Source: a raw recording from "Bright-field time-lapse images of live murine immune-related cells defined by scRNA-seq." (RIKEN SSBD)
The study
The depositors filmed single live mouse cells, then isolated each with an automated cell picker and assigned its type by single-cell RNA sequencing. One set covers three cell lines (T cell, leukemia, hematopoietic progenitor), the other primary blood mononuclear cells (CD4+ T, CD8+ T and B cells).

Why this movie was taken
It is one of many recordings pairing a cell's label-free appearance with its sequenced type; it was not chosen for any event and may be uneventful. The cell is typed as the hematopoietic progenitor line, imaged in a mixture of the three lines (inferred from the file name). Single-panel greyscale bright field, 20x objective, one focal plane; brightness is optical contrast and depends on focus, not a reporter. 30 frames, 1 min apart, 0 to 29 min. Field 32 x 32 µm, enlarged 4x (0.08 µm per pixel as shown), fixed contrast, no frames dropped or averaged. The crop appears re-centred on the cell in each frame (inferred), so travel across the dish cannot be read. No treatment, stimulus or control is recorded; medium, temperature and substrate are unknown.

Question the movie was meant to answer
What do the outline, surface and visible interior of this cell look like over 29 min, and do they change?

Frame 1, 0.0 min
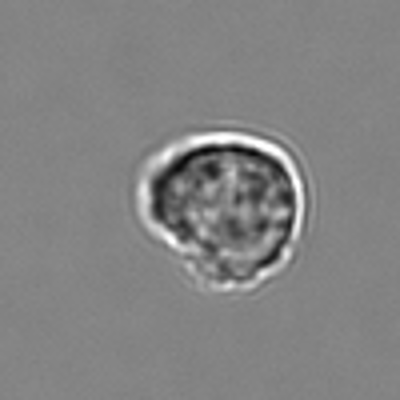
The subject is a single mouse hematopoietic progenitor, an immature blood-forming cell from a line that grows in culture. Cells of this kind normally divide while retaining the capacity to mature, and typically carry a large nucleus within a modest rim of cytoplasm holding mitochondria, vesicles and granules. Beneath the membrane, an actin-myosin cortex keeps a suspended cell round under tension. Where the cortex weakens or detaches, cytoplasmic pressure can push out a bleb, and where actin polymerises against the membrane, the cell can extend a ruffle or lobe. With no stimulus given, the recording asks how much this cell remodels its surface and contents by itself before its type is read from its RNA.

At the start the cell is about 13 µm across and looks intact, with a sharp refractile edge and a densely textured interior. It is already polarised in shape: most of the margin is a smooth arc, but one side bears a broad, low-contrast lobe set off by a shallow notch, with a scalloped edge. The cortex there is probably softer or actively protruding, though a still frame cannot separate a bleb from an actin-driven lobe. The mottling reflects organelles and possibly nuclear structure; without a label, I cannot place the nuclear boundary confidently.

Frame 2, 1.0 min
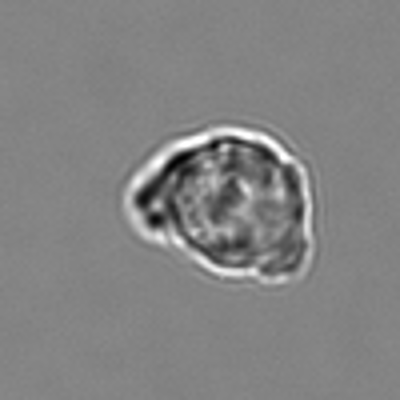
The progenitor is rapidly remodelling its cortex: within a minute its rounded body has stretched to about 15 µm, drawing one end into a blunt, tapered projection while the opposite end carries a small, thin lobe. Where the broad lobe sat, the margin is now smooth and taut. Either that lobe retracted and a new one formed nearby, or the same protrusion travelled around the margin, as circulating blebs do in some other suspended cells; a rolling cell could also contribute, and one-minute sampling cannot decide.

Actomyosin contraction along the flanks, pushing cytoplasm toward weaker or actively polymerising ends, would probably produce this shape. The tapered end now holds a compact dark granule or vesicle, separated by a curved boundary from a large rounded body, possibly the nucleus packed against one side. The interior mottling has also rearranged, through organelle movement, cell rotation or a shift in focal plane. The intact edge and retained contents suggest active shape change rather than lysis.

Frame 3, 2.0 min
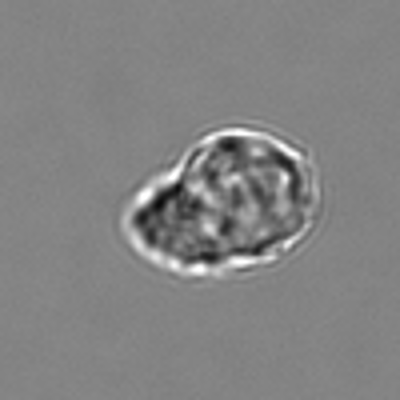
The progenitor keeps its elongated, polarised form but redistributes its contents: the tapered end has widened and filled with coarse, granular cytoplasm, while a shoulder on one flank now divides it from a rounder, smoother-edged half. Local cortical contraction there, or bulging of the rounded half beside it, could make this shape. The indentation is one-sided and no separated chromosomes are visible, so there is little reason to call it a division furrow.

The small corner lobe is gone, and a thin, pale rim now caps the rounded end outside a darker inner contour. This would fit a shallow bleb lifted off the cortex or a thin actin-driven sheet, and again the protrusion may have moved or been replaced. The compact granule and the curved boundary beside it can no longer be picked out, which weakens the earlier reading of that boundary as the nuclear edge; organelle flow, rolling or focus could each explain the loss.

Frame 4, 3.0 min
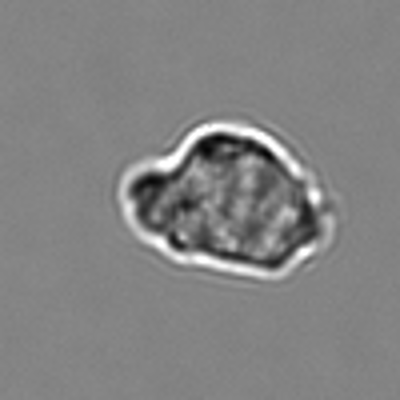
The progenitor is concentrating protrusion at its two ends. The granular end has narrowed into a rounded knob, while the broad pale cap at the opposite end has given way to a small, thin lobe projecting from a corner. The cell now spans about 17 µm, a little longer than a minute ago. Contraction of the cortex at the knob's base, pushing cytoplasm outward, would probably produce the knob; actin-driven extension could look similar.

The notch beside the knob persists for a second minute but has no matching notch on the opposite flank, so division still looks unlikely. Elsewhere the rounded margin has become straighter and angular, as if the cortex were pulled taut between corners, perhaps by contraction or local attachment to the dish. A small dark crescent with a bright centre near the knob's base could be a vesicle, but I cannot link it to the earlier granule. The finer, more even interior and thicker bright edge may partly reflect focus, so they are weak evidence of organelle rearrangement.

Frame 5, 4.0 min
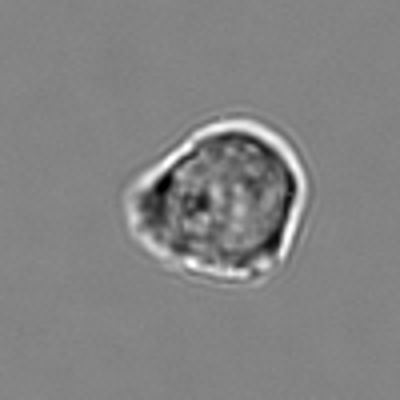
The progenitor has pulled its extended body back into a compact, teardrop-like form, shortening from about 17 to 14.5 µm while widening from about 12 to 13 µm. The knob has merged into a blunt, granular taper, and the notch at its base has been replaced by a straight flank. Cortical tension, with cytoplasm flowing back into the broadening body, would probably do this, though rolling could foreshorten the cell. Losing the notch so quickly further argues against a division furrow.

The old corner lobe is gone, and a small, thin protrusion now sits on the underside beside an uneven edge, so retraction and new protrusion probably continue together.

A round, finely mottled body about 9 µm across now stands out, with dark wedges of cytoplasm at the taper and opposite corner. It is probably the nucleus, reviving the reading from 1 min, although focus may have helped reveal it. A dark spot within its outline could be a nucleolus or an overlying granule.

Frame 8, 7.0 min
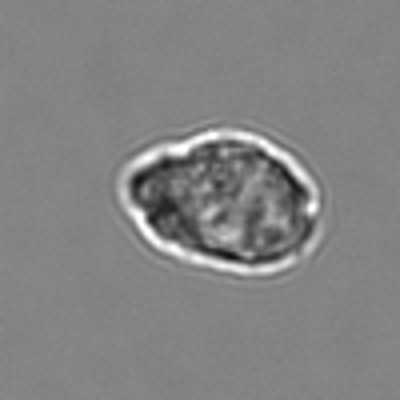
The progenitor holds its teardrop shape for two minutes, then stretches again between 6 and 7 min. It lengthens from about 14.5 to 16.5 µm while narrowing from about 12 to 11 µm. Cortical contraction along the flanks, squeezing contents lengthwise, would probably do this, though a tilt or change in cell height could contribute. The taper stays on the same side throughout, suggesting a stable polarity axis rather than free tumbling.

The margin changes faster than this axis: the underside lobe has smoothed by 5 min, the taper is scalloped at 6 min, and by 7 min it is smooth again. A thin lobe then sits at the opposite end beside a small notch, consistent with repeated local protrusion and retraction.

The probable nucleus remains discernible until 6 min, with a dark spot near its taper-facing side, so that spot is probably a real nucleolus or granule. Both are hard to follow at 7 min, so nuclear deformation cannot be separated from organelle movement or focus.

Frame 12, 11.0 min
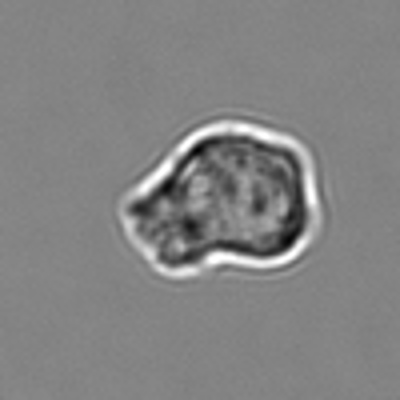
The progenitor relaxes its stretched form and concentrates protrusion on one side. By 8 min it has shortened from about 16.5 to 15 µm, with the lobe opposite the taper gone. At 9 min it pushes a small knob from the underside, roughly perpendicular to its earlier long axis, so the axis I called stable at 7 min can be locally challenged.

By 10 min that knob is gone, and a broad, thin, scalloped fringe spreads between its site and the old taper while the remaining margin becomes smooth and round. The ragged edge fits actin-driven ruffling better than one smooth bleb, though clustered small blebs are possible. By 11 min the fringe has become a broad, two-cornered projection containing granular cytoplasm, and the cell has lengthened again from about 14.5 to 16 µm.

The probable nucleus again appears as a large rounded body, within the smooth half. The indentation beside the projection is probably cortical contraction, with cytoplasm displaced ahead of the bulky nucleus. Against the faint fixed background the cell has stayed within about 3 µm of its starting place with no steady heading, so this projection cannot be called front or rear.

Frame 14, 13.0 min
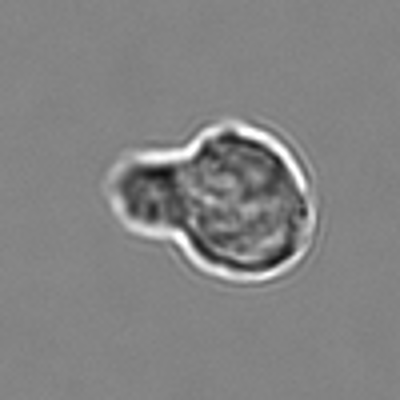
The progenitor gathers its broad, two-cornered projection into one stout, blunt process with a neck. At 12 min this is a stubby lobe bent toward the underside, with a deep notch on that side only. By 13 min it has straightened, is 6 to 7 µm wide and meets the body at indentations on both flanks, while the whole cell stays about 17 µm long. The process was therefore swung and reshaped rather than pushed further out. A contractile actomyosin collar narrowing its base could do this, though a cylinder extending past a bulky nucleus would look similar.

The one-sided notch can no longer serve as my argument against division. Still, the process is much smaller than the body and holds dark, granular cytoplasm with no visible second nucleus, so a protrusion fits better. The probable nucleus seems to stay in the rounded body. Cultured human blood progenitors form a uropod, a rear process, when they polarise and migrate [PMC2794375], but this cell has shown no sustained travel so far, so its process cannot be called a rear.

At the opposite end, a thin pale lobe at 12 min gives way to a shallow rim at 13 min, so this end remains active.

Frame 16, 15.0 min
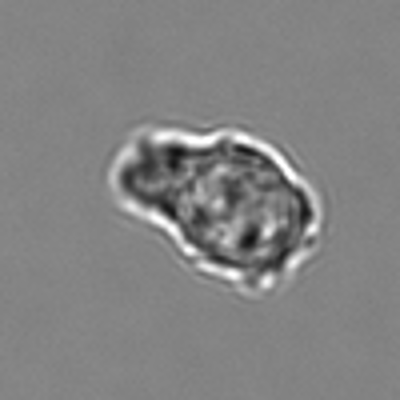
The progenitor tightens the neck of its stout process, then releases it within a minute. At 14 min the process rounds into a granular knob about 6 µm across, with a deep cleft on one flank and a small bright bead on the other, while the body broadens. By 15 min the cleft has opened into a shallow dip and the process merges more broadly into the body, while the cell keeps its length near 17 µm. A transient actomyosin constriction that relaxes would probably do this, though folding of the process against the body could also produce the cleft. Its rapid reversal, with no second nucleus visible in the knob, argues strongly against cytokinesis.

At the opposite end, a smooth corner at 14 min gives way to small, uneven lobes at 15 min, probably new blebs or ruffles. The probable nucleus stays in the body; a dark spot now appears over it, far from the process, and cannot be linked to the earlier spot.

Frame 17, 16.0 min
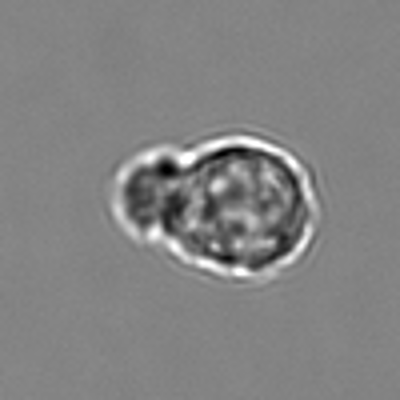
The progenitor tightens its neck again, at about the junction that opened a minute ago. The process, which had merged broadly into the body, is once more a rounded, granular knob 6 to 7 µm across, with notches on both flanks, and the whole cell shortens from about 17 to 16 µm. Repeated constriction here would fit a contractile cortical collar that relaxes and re-engages, perhaps just ahead of the bulky nucleus, although a change in how the process is tilted could also sharpen the notches. The knob still shows no second nucleus, so it remains a protrusion rather than a daughter cell.

The small lobes at the opposite end have been withdrawn into a mostly smooth arc, so protrusion there again lasts about a minute. The probable nucleus fills the rounded body within a dark rim of cytoplasm. The prominent dark spot over it is gone, more consistent with a moving granule or focus shift than a fixed nucleolus. A compact dark granule now sits at the neck and may be one already in the process.

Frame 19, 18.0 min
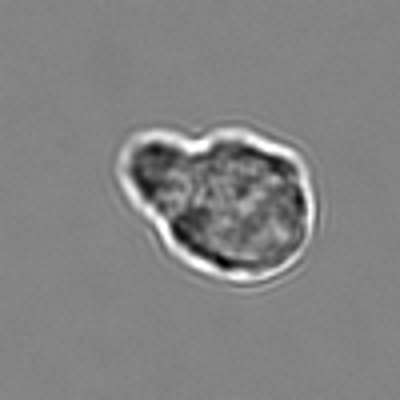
The progenitor loosens one side of its neck and reshapes the process without reabsorbing it. At 17 min the rounded knob becomes a tapered process with small, ragged, pale projections at its tip, while the underside notch is replaced by a long straight flank. By 18 min the tip is smooth and blunt again, and the underside is only gently concave. The ragged tip probably reflects brief actin ruffling or small blebs, withdrawn within a minute.

The notch on the opposite flank persists throughout and is deep at 18 min, so the process now bends toward that side. This weakens my collar that constricts and relaxes as a ring: local cortical tension on one flank, or bending at the edge of the bulky nucleus, fits at least as well.

Dark, granular cytoplasm still fills the tip. The other end forms no clear new lobe but becomes more angular by 18 min. The probable nucleus is harder to outline as the interior texture becomes finer, possibly through focus.

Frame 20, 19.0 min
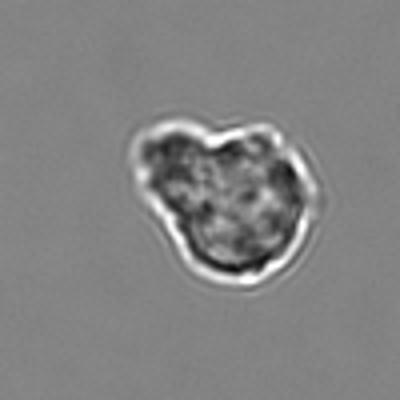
The progenitor broadens the base of its process, drawing it in only slightly, while opening a new protrusive site on the far side of the persistent notch. The whole cell shortens little, from about 16.5 to 16 µm, so its heart-shaped outline comes mainly from local reshaping. Cytoplasm is probably redistributing toward the process base and the new site as cortical tension changes, though tilting of the process could contribute.

The notch survives a further minute but becomes a wider V, bordered by a small new corner lobe enclosing a pale, vesicle-like spot. A local bleb or actin-driven bulge could make this lobe. Because the opposite flank stays nearly straight, one-sided tension or bending again fits better than a contracting ring. The process also gains a slightly uneven side, and a faint corner appears at the opposite end.

The curved lower edge of the probable nucleus is clearer inside a dark cytoplasmic rim. A central dark spot appears in roughly the same place in both frames, so it may be one nucleolus or granule.

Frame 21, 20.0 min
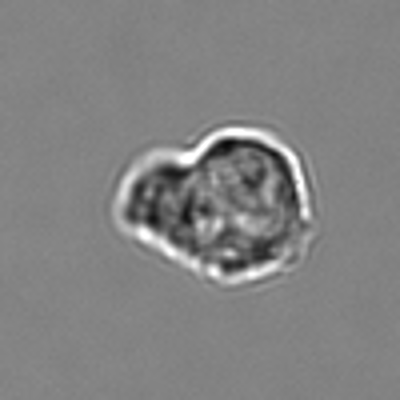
The progenitor swings its process out to one side and shifts its bulky contents toward the opposite flank, while its length stays near 16 µm. The process has turned by roughly 30° and is again a distinct blunt lobe packed with coarse granules. Bending at its base or rotation of the whole cell could turn it. The notch survives, but the corner lobe with its pale spot has been replaced by a smooth, taut arc, so that bulge also lasted about a minute.

The probable nucleus now lies beneath this arc, bordered by a thin dark rim of cytoplasm, whereas a minute ago its clearest edge faced the underside. A modest in-plane turn would not explain that, so the nucleus probably shifted or the cell rolled, although focus may contribute. As before, the notch lies where the process meets this rounded body, favouring bending around the nucleus over a contractile ring.

The underside has become straight and angular, and a thin, pale, irregular lobe appears at the end away from the process, probably a new ruffle or small bleb.

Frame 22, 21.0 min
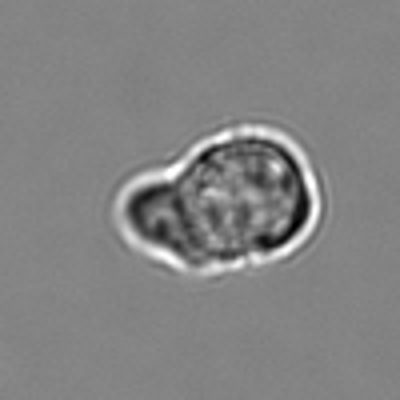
The progenitor sorts itself into two compartments: a rounded body almost filled by the probable nucleus, and a smooth, blunt process of cytoplasm. The nucleus appears as a mottled body 9 to 10 µm across, close to its size at 4 min, and its curved edge now continues across the base of the process. The flanks dip about where this edge meets the process, strengthening the idea that the bulky nucleus sets the position of the neck. The old notch is shallower and a gentle dip has returned on the underside, so weak contraction around the neck remains possible.

The thin lobe at the opposite end has been withdrawn into a smooth arc, beneath which a dark crescent of cytoplasm has thickened; the angular underside has also rounded. Cortical tension probably smoothed both regions. Several dark spots within the nuclear outline could be nucleoli, chromatin or overlying granules. The thicker bright edge suggests a focus change, which may also sharpen the nuclear boundary and make the process look less granular.

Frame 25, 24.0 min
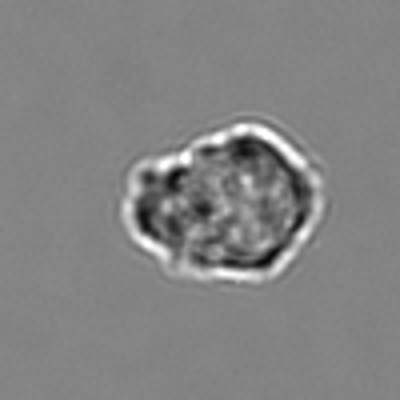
The progenitor dissolves its two-compartment shape, widening the process into the body and shifting protrusion onto the flank over the probable nucleus. Its length stays near 16 µm, so contents were probably redistributed, not the whole cell pulled in. At 22 min the process is broader and coarsely granular, and a pale corner lobe rises from the body's formerly smooth arc. By 23 min two lobes flank a bright bead there, the notch has nearly flattened and the underside bulges. By 24 min those lobes have merged or withdrawn into a single blunt apex, leaving an angular outline with small scallops by the process.

Clustered blebs or ruffles could account for the lobes, with cortical tension straightening the margins between them.

The process-facing nuclear edge is lost, though focus may contribute, while the opposite edge remains traceable at 24 min. A dark spot near the process base recurs from 22 to 24 min and may be one granule. If it marks that base, the bulky nucleus alone cannot maintain the neck; local tension probably matters too.

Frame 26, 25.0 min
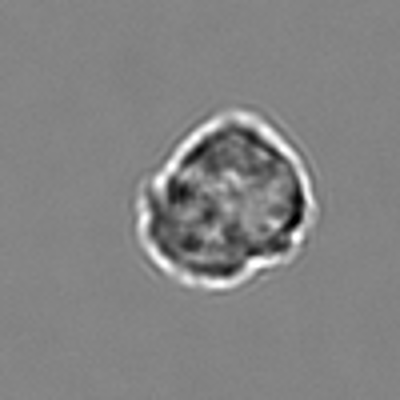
The progenitor takes its process back into the body and becomes almost as wide as it is long, shortening from about 16 to 14 µm while its width grows from about 12 to between 13 and 14 µm. Cytoplasm has probably flowed back from the process into the underside, which now bulges as a broad, smooth arc. Rolling could also foreshorten the process.

The scallops along the flank between apex and process have been pulled into a taut, nearly straight margin, as cortical tension would do, but the blunt apex remains. Protrusion shifts elsewhere: a thin, pale lobe lies outside a bright bead at the old process's shoulder, and a second small lobe appears at the opposite end, beside a new underside notch. Both are probably small blebs or ruffles.

Two dark spots now lie about 3 µm apart near the former process base: a strong one at its shoulder and a weaker one deeper inside, where the earlier spot lay. A similar pair was present at 24 min, so these may be the same granules, but position and spacing alone cannot confirm it. A curved edge, probably nuclear, borders the cytoplasm by the new notch, but the rest of the nuclear outline is unclear.

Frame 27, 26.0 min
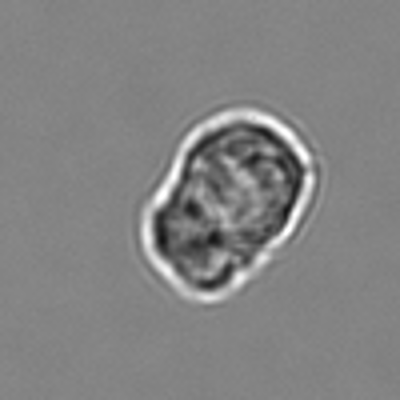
The progenitor re-elongates within a minute and rebuilds a broad, blunt process from the half of the cell where it had just merged into the body. It lengthens from about 14 to 16 µm and narrows from about 14 to between 11 and 12 µm, with a shallow dip on each flank marking off the process. Flank tension squeezing cytoplasm lengthwise would probably do this. The new process points about 60° away from its direction at 24 min, toward the former underside bulge. Either the protrusive site moved round the cortex or the cell turned, so some polarity may persist but it is not a fixed axis.

Both small lobes and the blunt apex are gone, leaving smooth arcs, and the underside notch has flattened to a slightly uneven edge, so these protrusions again last only a minute or two.

Two dark spots near the process base keep a similar spacing, about 3 µm, to the pair seen at 25 min, and may be the same granules carried along together. The probable nucleus occupies the rounded body, but its process-facing edge is indistinct, and the thicker bright rim hints at a focus change.

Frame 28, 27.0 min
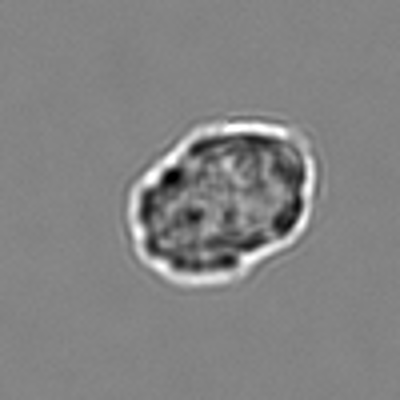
The progenitor loses its process again without shortening much: the broad lobe spreads into the body, while the cell stays about 16 µm long and 12 µm wide and its long axis turns by roughly 25°. Cytoplasm was probably redistributed around the cell, though partial rolling could also shift the axis. One flank dip has become a straight, taut margin, whereas the underside dip persists beside a shallow bulge about 5 to 6 µm wide. Dark, granular material fills this bulge, so cytoplasm has entered it, as in a broad bleb or low lobe. At the opposite end, a corner with a faint, thin edge suggests new local protrusion.

A very dark spot now lies against the taut flank, with two weaker spots deeper inside. Because these allow different pairings with the earlier granules, my suggestion that one pair travels together is unconfirmed. Dark cytoplasmic bands border a mottled centre, probably including the nucleus, but its edge cannot be traced.

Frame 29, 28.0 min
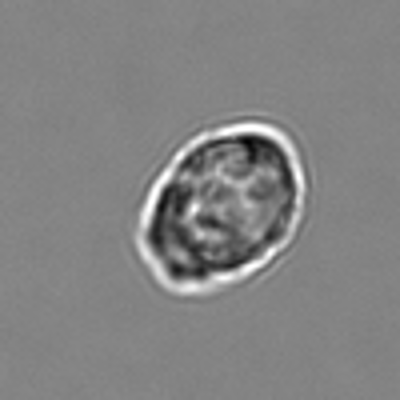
The progenitor smooths almost its whole surface and settles into an egg shape, gathering cytoplasm at one blunt end. Its length (about 15 to 16 µm) and width (about 12 µm) barely change, but its long axis swings back by roughly 20°, reversing most of the previous minute's turn. The low underside bulge has narrowed into a granular corner at the blunt end, with only a faint dip beside it. The straight flank has relaxed into an arc, and the opposite corner is gone. Cortical tension probably rounded these margins. A to-and-fro swing fits wobbling, or bulges that shift the outline, better than steady rolling in one direction.

A curved dark edge now separates cytoplasm at the blunt end from a mottled body about 9 to 10 µm across, probably the nucleus, at the size seen at 4 and 21 min. Patches within it could be chromatin, nucleoli or overlying organelles, though focus may help reveal them. The very dark flank spot has given way to an elongated band, so it cannot be followed as one granule; a deeper spot roughly keeps its place.

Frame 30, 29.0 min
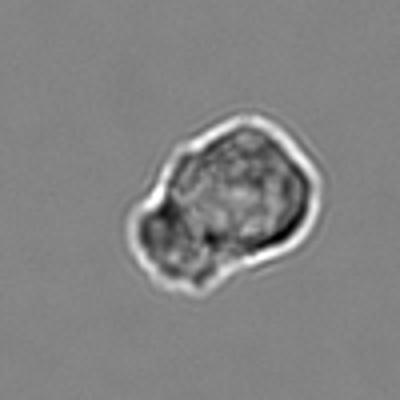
The progenitor rebuilds a distinct process at its blunt, granule-rich end within a minute, breaking the smooth egg shape. The process is about 8 µm wide, with a sharp notch on one flank and a shallower dip on the other; the cell stays about 16 µm long and 12 µm wide, so contents were probably reshaped rather than gained. Unequal cortical tension near the junction with the bulky, probable nucleus would explain this better than an even ring.

A small corner on the process, a low bulge beside the notch and new angles on the body suggest local blebs or ruffles between taut margins. Dark cytoplasm thickens into a crescent along the body's underside, and a dark spot lies near the process base, possibly the deeper spot from 28 min.

Over 29 min the cell repeatedly reshapes yet keeps an intact edge and never divides. Its granular process recurs, whereas small lobes usually last a minute or two. Measured against the faint fixed background, the cell wobbles by about 1.5 µm each minute but ends only about 3 µm from where it began, so all this remodelling brings no sustained migration. Without molecular data, the mechanism remains open.

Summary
A blood progenitor's shape reflects a balance between its contractile actomyosin cortex, cytoplasmic pressure, local actin-driven or bleb-like protrusion, and a bulky nucleus. No label shows these parts here, so their roles are inferred. The cell was rounded at 0 min, about 13 µm across with one scalloped lobe, then stretched to about 17 µm by 3 min and rounded up again at 4 min. It lengthened once more by 7 min, and at 10-11 min spread a ragged, then two-cornered, projection on one side. From 12 min this gathered into a stout, granule-rich process. Its neck deepened at 14 min, opened at 15 and returned at 16, and a one-sided notch dominated at 18 min. A mottled body 9-10 µm across, probably the nucleus, filled the rounded half at 21 min. The process merged into the body at 25 min, reappeared at 26 pointing about 60° away from its direction at 24 min, spread at 27 and was distinct again at 29 min. The edge stayed intact, the cell did not divide, and it wobbled without travelling more than about 3 µm from its start.

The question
The movie answers the question clearly for outline and surface, and partly for the interior. The outline changes nearly every minute, from rounded (0 min) to tapered (7 min), notched with a blunt process (18 min), angular (24 min) and process-bearing again (29 min). From 12 min the length mostly stays at 16-17 µm, so much of this is reshaping rather than extension. The surface alternates between smooth arcs, straight margins and small lobes that usually last a minute or two. Inside, coarse granular cytoplasm repeatedly occupies the process, while a probable nucleus lies in the rounded part, clearest at 4, 21 and 28 min. Its boundary and individual granules cannot be followed continuously, because focus, rolling and true movement are confounded. Nothing here shows whether this appearance distinguishes progenitors from the other lines. Another progenitor of the set also formed a granule-rich taper late in its movie, and two leukemia cells kept rounder, steadier outlines, but so few cells cannot settle it.

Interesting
1. The granular process keeps to one half of the cell (12-24, 26 and 29 min), suggesting lasting polarity, although its axis swings by about 60° after 24 min. Cultured human blood progenitors form a uropod when they polarise and migrate [PMC2794375], but this cell showed no sustained travel and no net movement away from the process. I am moderately confident of the recurrence, less of polarity because the cell may roll, and doubtful of a working uropod. Labelled ezrin or CD44 and the centrosome, on an adhesive surface and with a chemokine, would test it.

2. The neck often lies beside the probable nucleus, with unequal notches (18, 21, 29 min). The nucleus may set where the cell bends while local tension deepens one flank. Confidence is low to moderate: at 24 min the neck had largely gone, so the nucleus alone is insufficient. A DNA dye, labelled myosin II and acute myosin inhibition would separate these causes.

3. Small lobes appear and vanish within a minute or two at changing sites (15, 19 and 25 min). Their turnover is well supported. Blebs elsewhere retract as a new cortex assembles beneath their membrane and contracts [PMC3989058], but whether these are blebs or ruffles is not shown, and handling stress could contribute. Second-scale imaging of membrane and F-actin, with Arp2/3 or myosin inhibition and varied culture conditions, would help decide.

